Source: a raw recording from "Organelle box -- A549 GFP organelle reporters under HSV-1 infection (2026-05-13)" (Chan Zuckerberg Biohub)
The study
Live A549 human lung adenocarcinoma cells, each well carrying one GFP-tagged organelle marker, are left uninfected or infected with mCherry-tagged herpes simplex virus 1 at MOI 3 and imaged by spinning-disk confocal every 3 hours.

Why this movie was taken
It is one field of the uninfected control, well A5, for the RPL36 marker (8 control fields; 15 infected fields in well B5). Fields of one well may overlap and are not independent replicates. Top left: GFP-RPL36, a marker for ribosomes, as a maximum projection that may not span the cells' whole depth. Top right: label-free phase reconstructed from brightfield, one plane. Bottom left: the virus's mCherry channel, one plane; no virus was added to this well. Bottom right: Hoechst (DNA), one plane. Eight frames, at 0 to 21 h after virus was added to the infected wells; cells can move, divide or detach unseen between frames. Scale 0.352 µm per pixel. Fluorescence is reduced in size, with gamma 0.7 and fixed contrast, and the brightest parts can saturate. There is no correction for bleaching, drift or focus. Nobody chose the recording for what it shows.

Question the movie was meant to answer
Without virus, how do the cells, their RPL36 signal and their nuclei look over 21 h, as a baseline for the infected wells?

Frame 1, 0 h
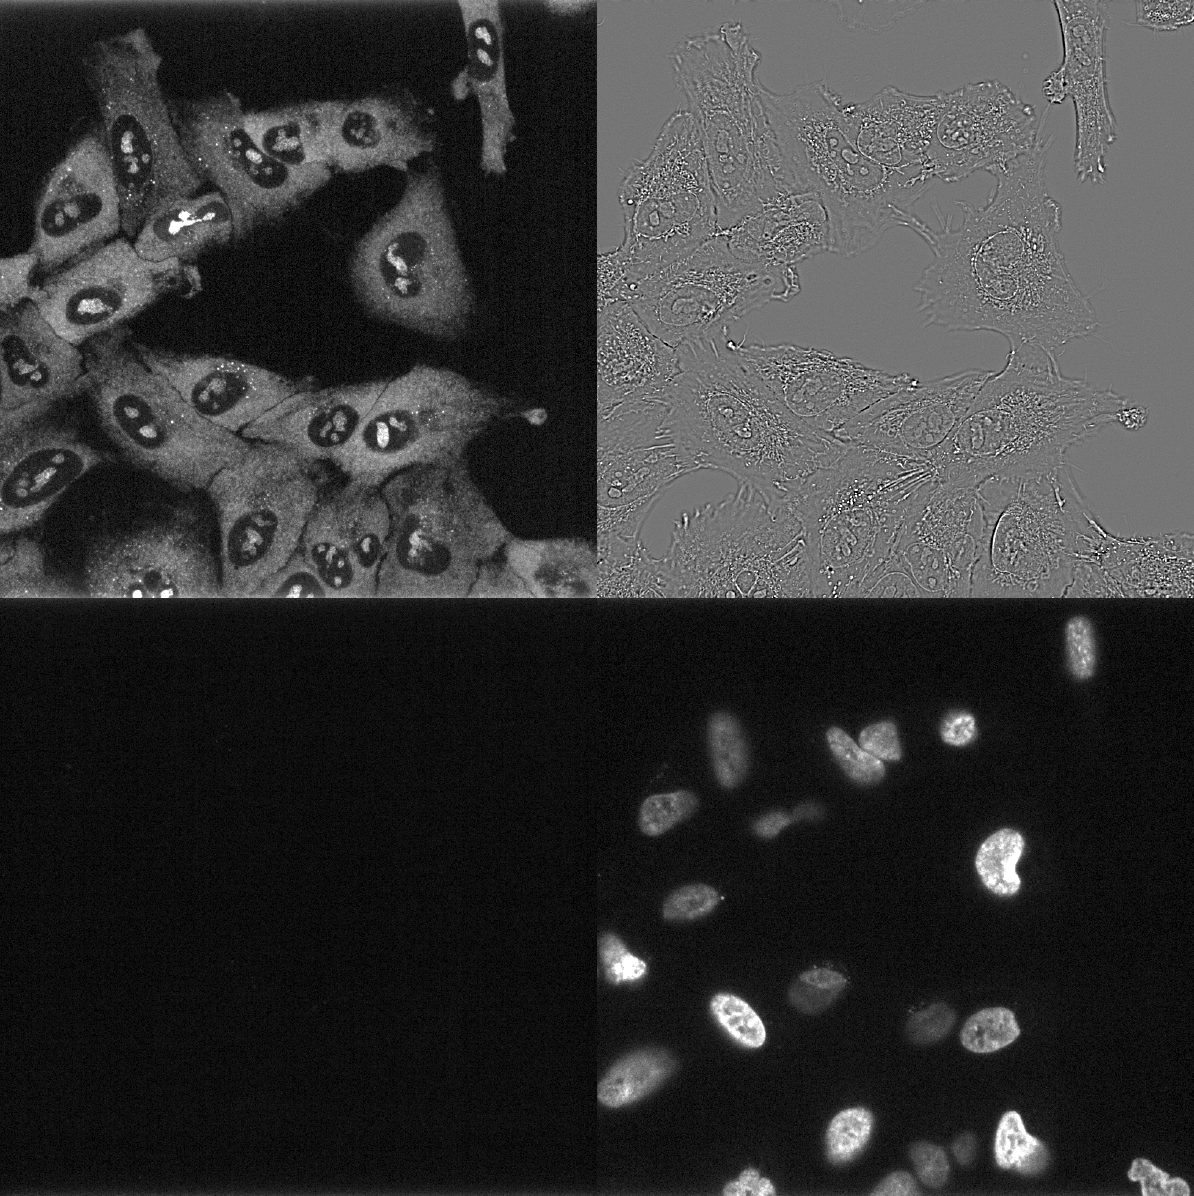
These A549 cells are building ribosomes, and GFP-RPL36 marks both ends of that production line. RPL36 is a protein of the large (60S) subunit: it is made in the cytoplasm, imported into the nucleus, assembled with rRNA in nucleoli, then exported within pre-60S particles. The signal fits that route, with one to several bright nucleoli per nucleus, a dark nucleoplasm where little RPL36 lingers, and a cytoplasm filled by what is probably mostly mature ribosomes. Some tagged protein could be unassembled, which the image cannot separate.

In other work, HSV-1 takes over host translation, builds replication compartments in the nucleus and disrupts nucleoli. This uninfected well shows what the same features do without virus, and the mCherry channel is accordingly empty.

At 0 h the cells form a spread, incomplete epithelial sheet around an open gap, with adherent edges, thin protrusions and granular perinuclear cytoplasm in phase. No clear mitotic figure is visible, so the nuclei shown are apparently in interphase. Nucleoli already differ in number, shape and brightness, and some nuclei are indented or constricted, so irregularity alone would not indicate infection. Hoechst brightness varies widely, probably from uneven dye uptake, DNA content and the single focal plane.

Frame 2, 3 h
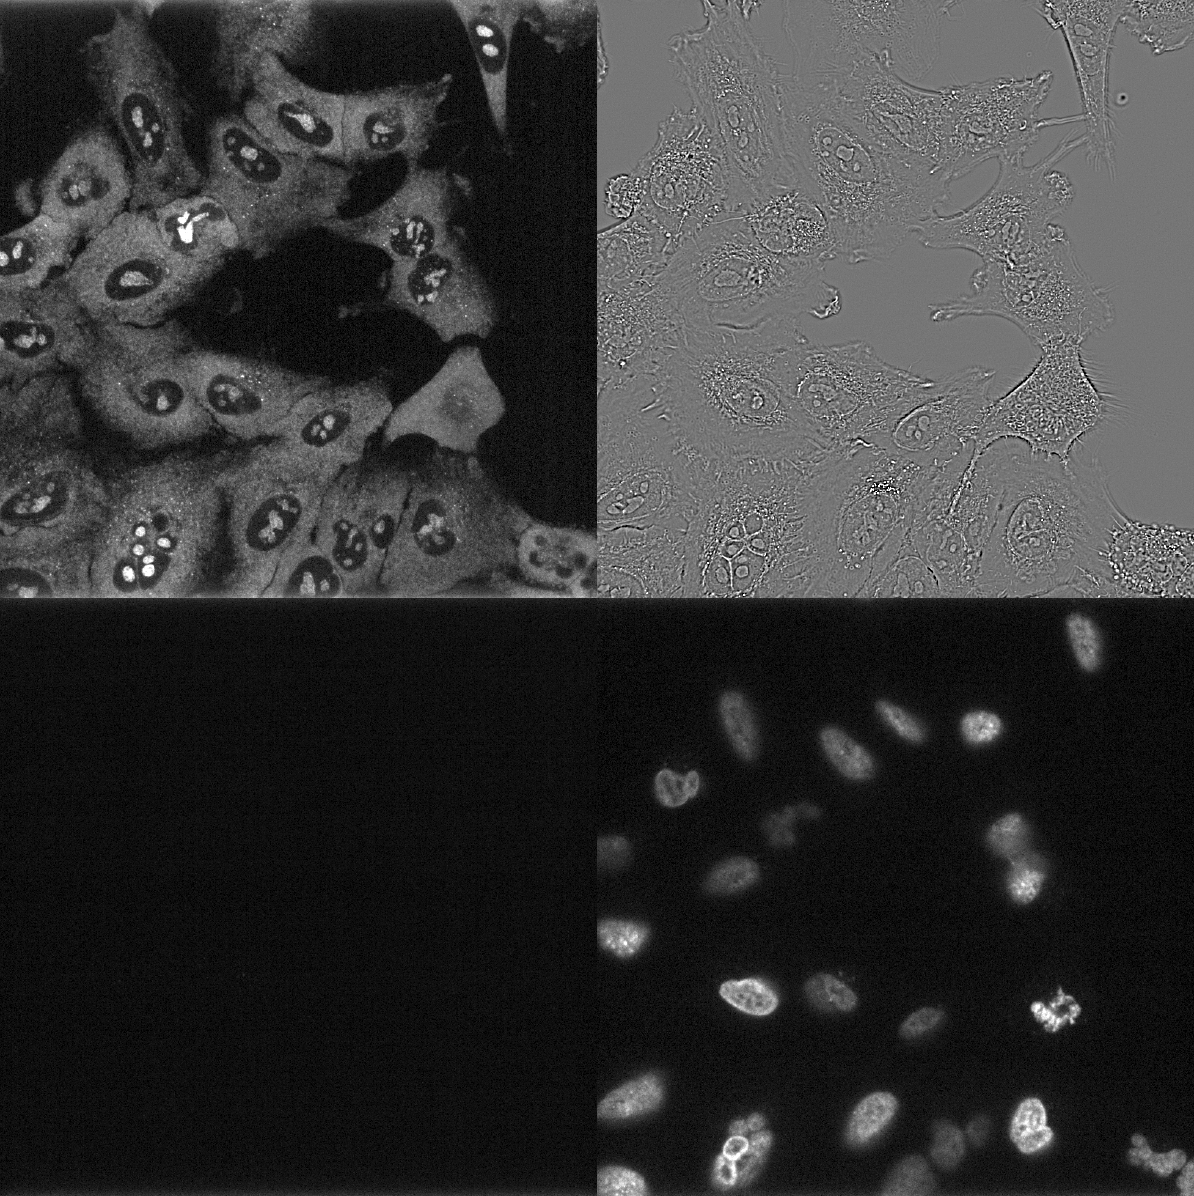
One cell at the gap's edge has entered mitosis. Its chromosomes are condensed into an irregular ring, consistent with prometaphase, and it has contracted, with thin fibres still attached to the substrate. It is probably the nearby cell that had bright nucleoli at 0 h. Now it has no distinct nucleoli or dark nucleoplasm, and RPL36 fills it almost evenly. In other work, mitotic kinases shut down rRNA transcription and the nuclear envelope breaks down, which would mix nuclear and cytoplasmic pools this way.

Just above it, the spread cell with the bright, kidney-shaped nucleus has been replaced by two smaller adjoining cells. They are probably its daughters, though the division itself was missed. Their nucleoli are split into many small pieces, which fits nucleoli still fusing after mitosis.

A multilobed nucleus, now fully in view at the lower edge, has nucleoli in several lobes, perhaps from an earlier faulty mitosis. The mCherry channel remains empty, so nucleolar loss and lobed nuclei also occur without detectable virus.

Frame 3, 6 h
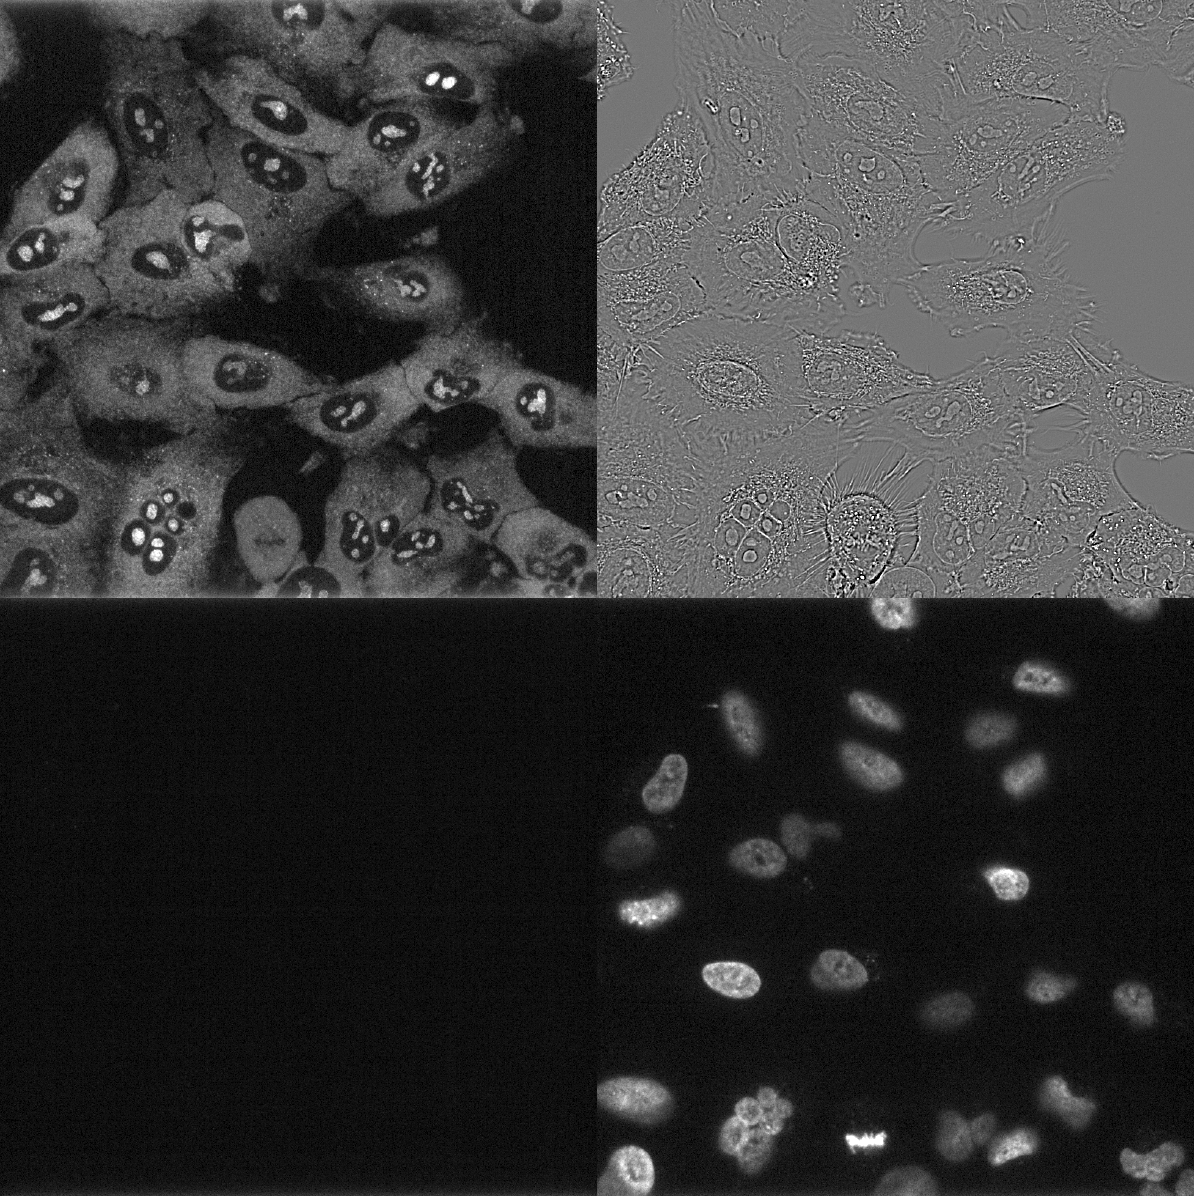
A second cell has now reached metaphase, and two divisions have probably finished since 3 h. Beside the multilobed cell, a spread cell with a large oval nucleus and several nucleoli has rounded up on a fringe of retraction fibres. Its chromosomes form a tight plate seen edge-on. RPL36 fills the rest of the cell evenly but is low over the plate, as expected if ribosomes are excluded from packed chromatin.

Where the prometaphase cell sat, two spread, adjoining cells now have clear nucleoli and dark nucleoplasm. If they are its daughters, nuclear import and nucleolar assembly recovered within 3 h, so mitotic loss of nucleoli is brief and reversible. Below them, the single bright, notched nucleus of 3 h has become two nuclei, each about half its area, with nucleoli in several pieces. They are probably daughters of a division that began and ended unseen. The earlier presumed daughters have probably separated, one moving up toward the sheet.

In the multilobed cell, one lobe still lacks a nucleolus, perhaps because it received no active rDNA. The mCherry channel remains empty.

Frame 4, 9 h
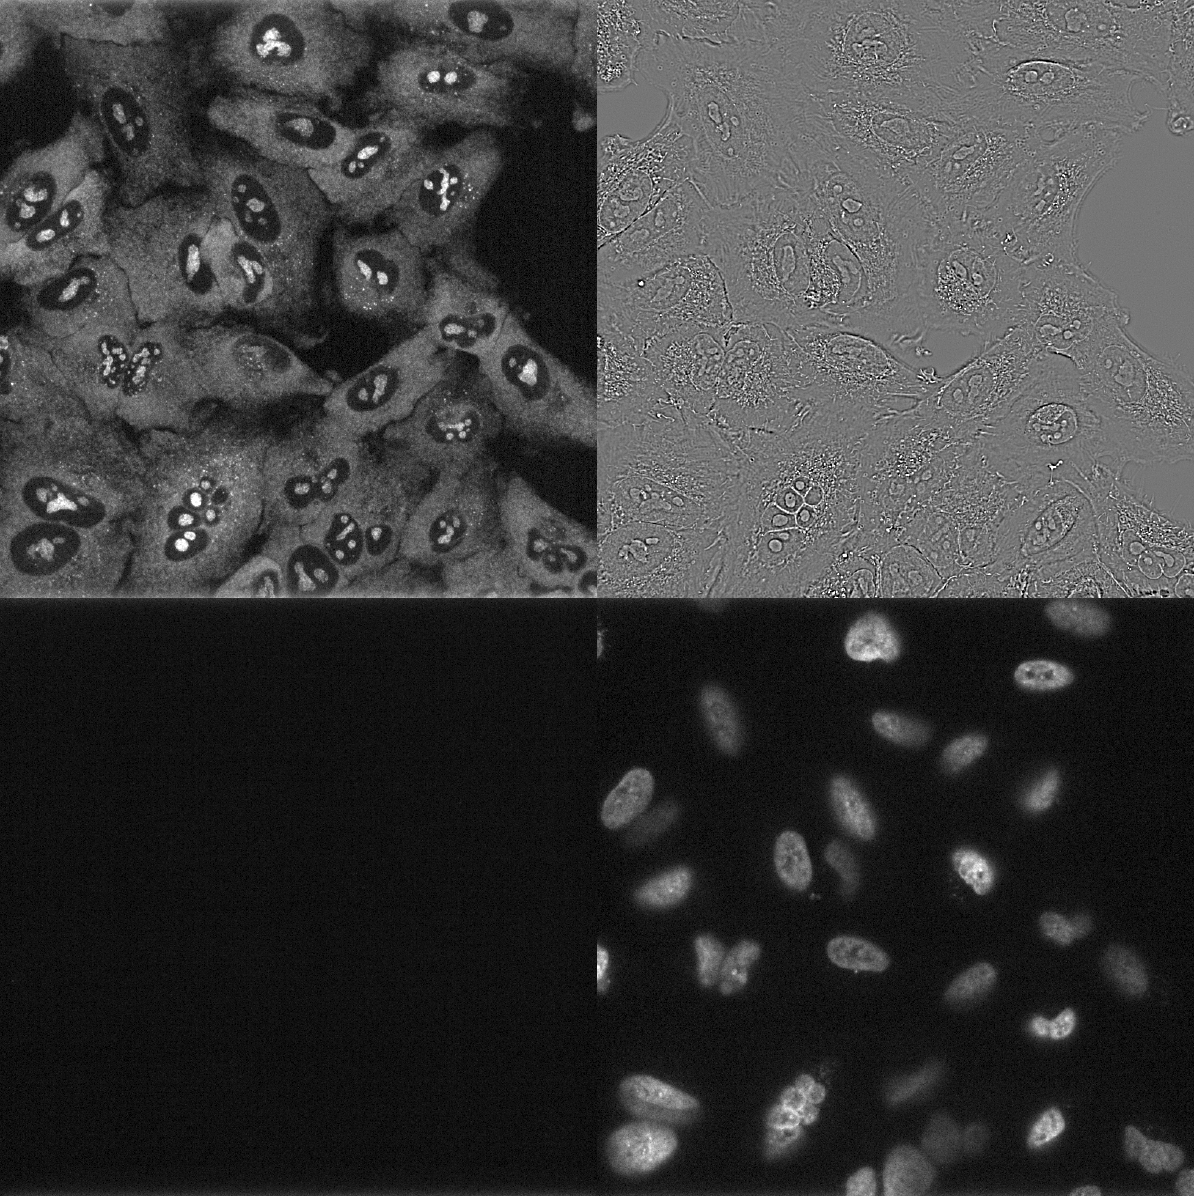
Divisions continue, and one can be partly read backward from its products. On the left of the sheet, the cell with the bright oval nucleus at 6 h has been replaced by two closely apposed, irregular nuclei, each with dimmer Hoechst and RPL36 broken into many small nucleolar pieces. They are probably early-G1 daughters rebuilding nucleoli at several rDNA sites. At 6 h that nucleus had faint nucleoli and little dark nucleoplasm, so it may already have been in late G2 or prophase. Its neighbour toward the gap now looks similar, with weakened nucleoli inside an intact nuclear outline, and may be approaching mitosis, though a reversible change in nucleolar activity could look the same.

The metaphase figure beside the multilobed cell is gone, and spread cells fill its place. It probably divided, but its daughters cannot be traced confidently. No clear mitotic figure is visible now. Spreading and migration have narrowed the gaps, and mCherry remains empty.

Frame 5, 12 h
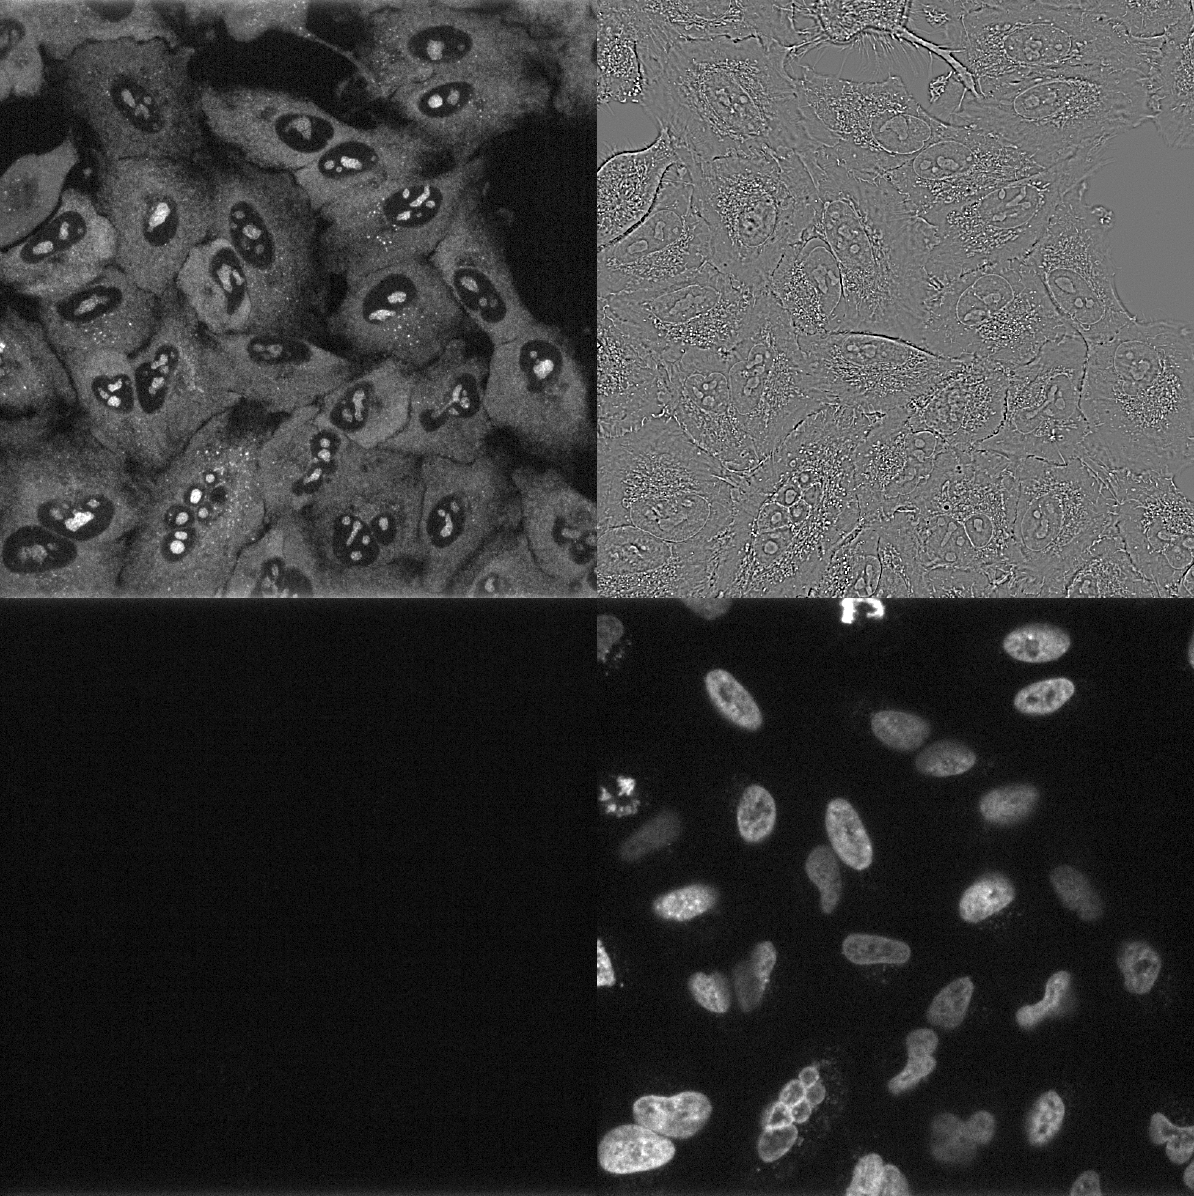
Two more cells have entered mitosis. At the upper edge, a cell has contracted onto a fringe of retraction fibres, opening a gap below it, and its condensed chromosomes form part of a ring cut off by the field edge. It is probably the cell with the large bright nucleus at 9 h. At the left edge, one of the two neighbouring cells has lost its nucleoli and dark nucleoplasm. Its chromosomes are clumped and unaligned while RPL36 fills it smoothly, which fits prometaphase better than a fragmenting, dying cell.

The presumed early-G1 daughters on the left have moved slightly apart, and their many small nucleolar pieces are now fewer and larger, supporting nucleolar fusion after mitosis. Their neighbour with weak nucleoli does not bear out my suggestion of approaching mitosis: it is apparently still one interphase cell, with a dark nucleoplasm again, so its change was probably reversible. The multilobed nucleus persists without dividing, and mCherry remains empty.

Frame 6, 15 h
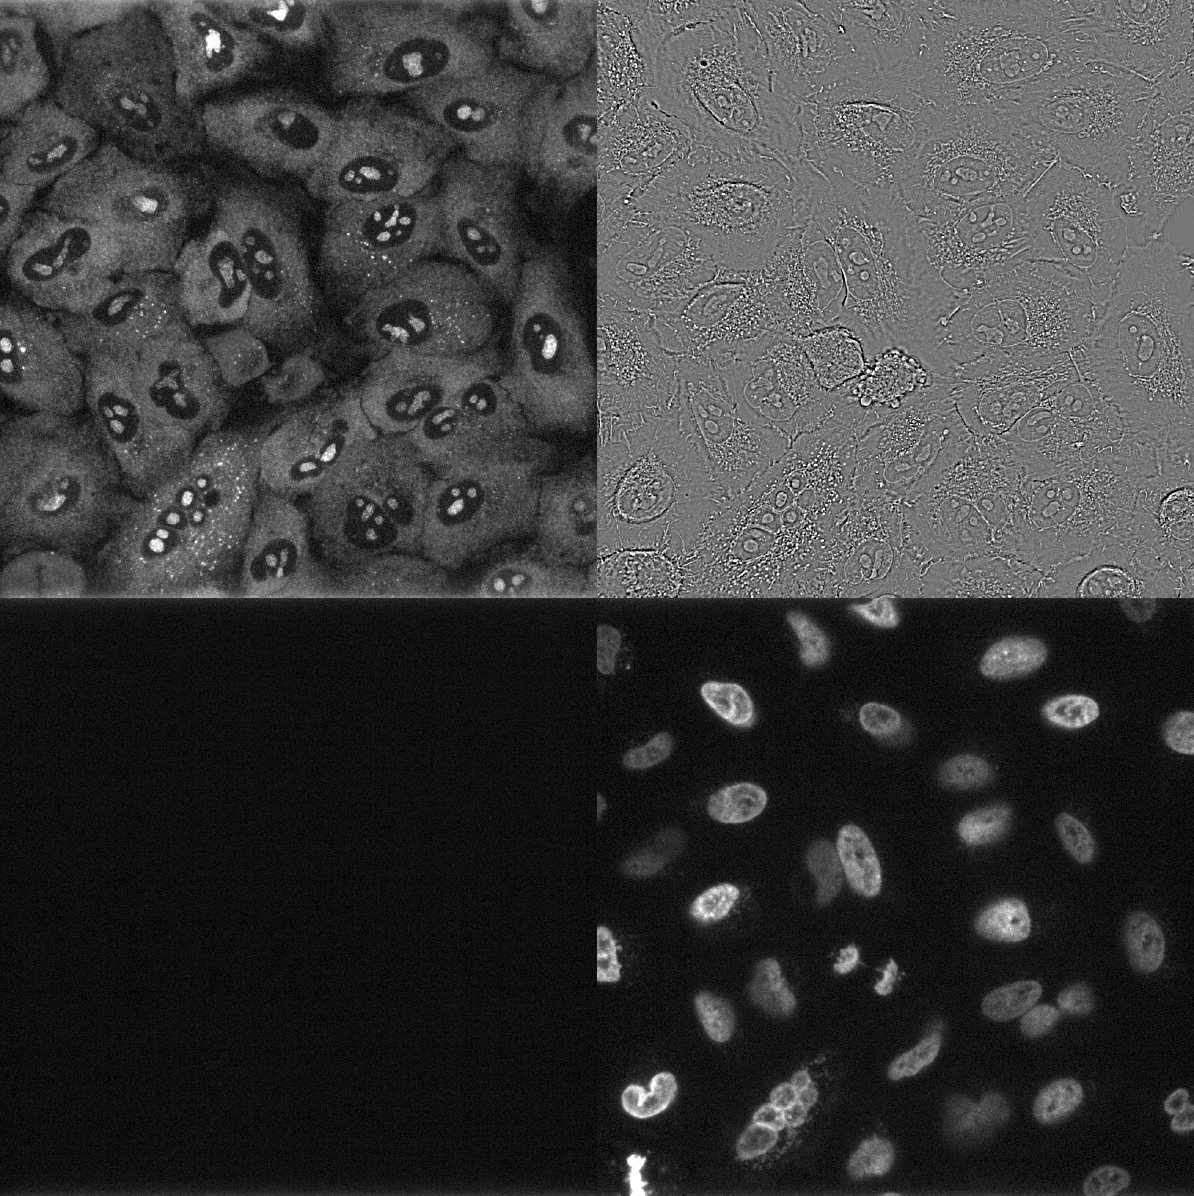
Division is now caught at its end. In the middle of the sheet, the flat cell with the elongated nucleus at 12 h has become two small, contracted cells, one smooth-edged and one covered in blebs. This is the neighbour whose nucleoli looked weak at 9 h, so its recovery by 12 h was followed by division within the next 3 h. The compact chromatin masses and absence of nucleoli in RPL36 fit late anaphase or telophase with cytokinesis under way. A faint Hoechst thread between the masses suggests a chromatin bridge, probably from DNA that has not fully separated. Blebbing alone could mean apoptosis, but the paired chromatin argues against it.

At the lower left, one of the two large neighbouring nuclei has probably entered metaphase, its edge-on plate again excluding RPL36.

The upper-edge mitosis of 12 h has given way to a likely daughter pair with especially bright nucleoli. At the left edge only one likely daughter is well in view, also with nucleoli and dark nucleoplasm. This supports recovery within 3 h. Near the right of the sheet, a dumbbell nucleus now appears as two rounded bodies in apparently one cell, perhaps still joined out of focus. RPL36 granules have become conspicuous in the multilobed cell. Spreading has nearly closed the gaps, and mCherry remains empty.

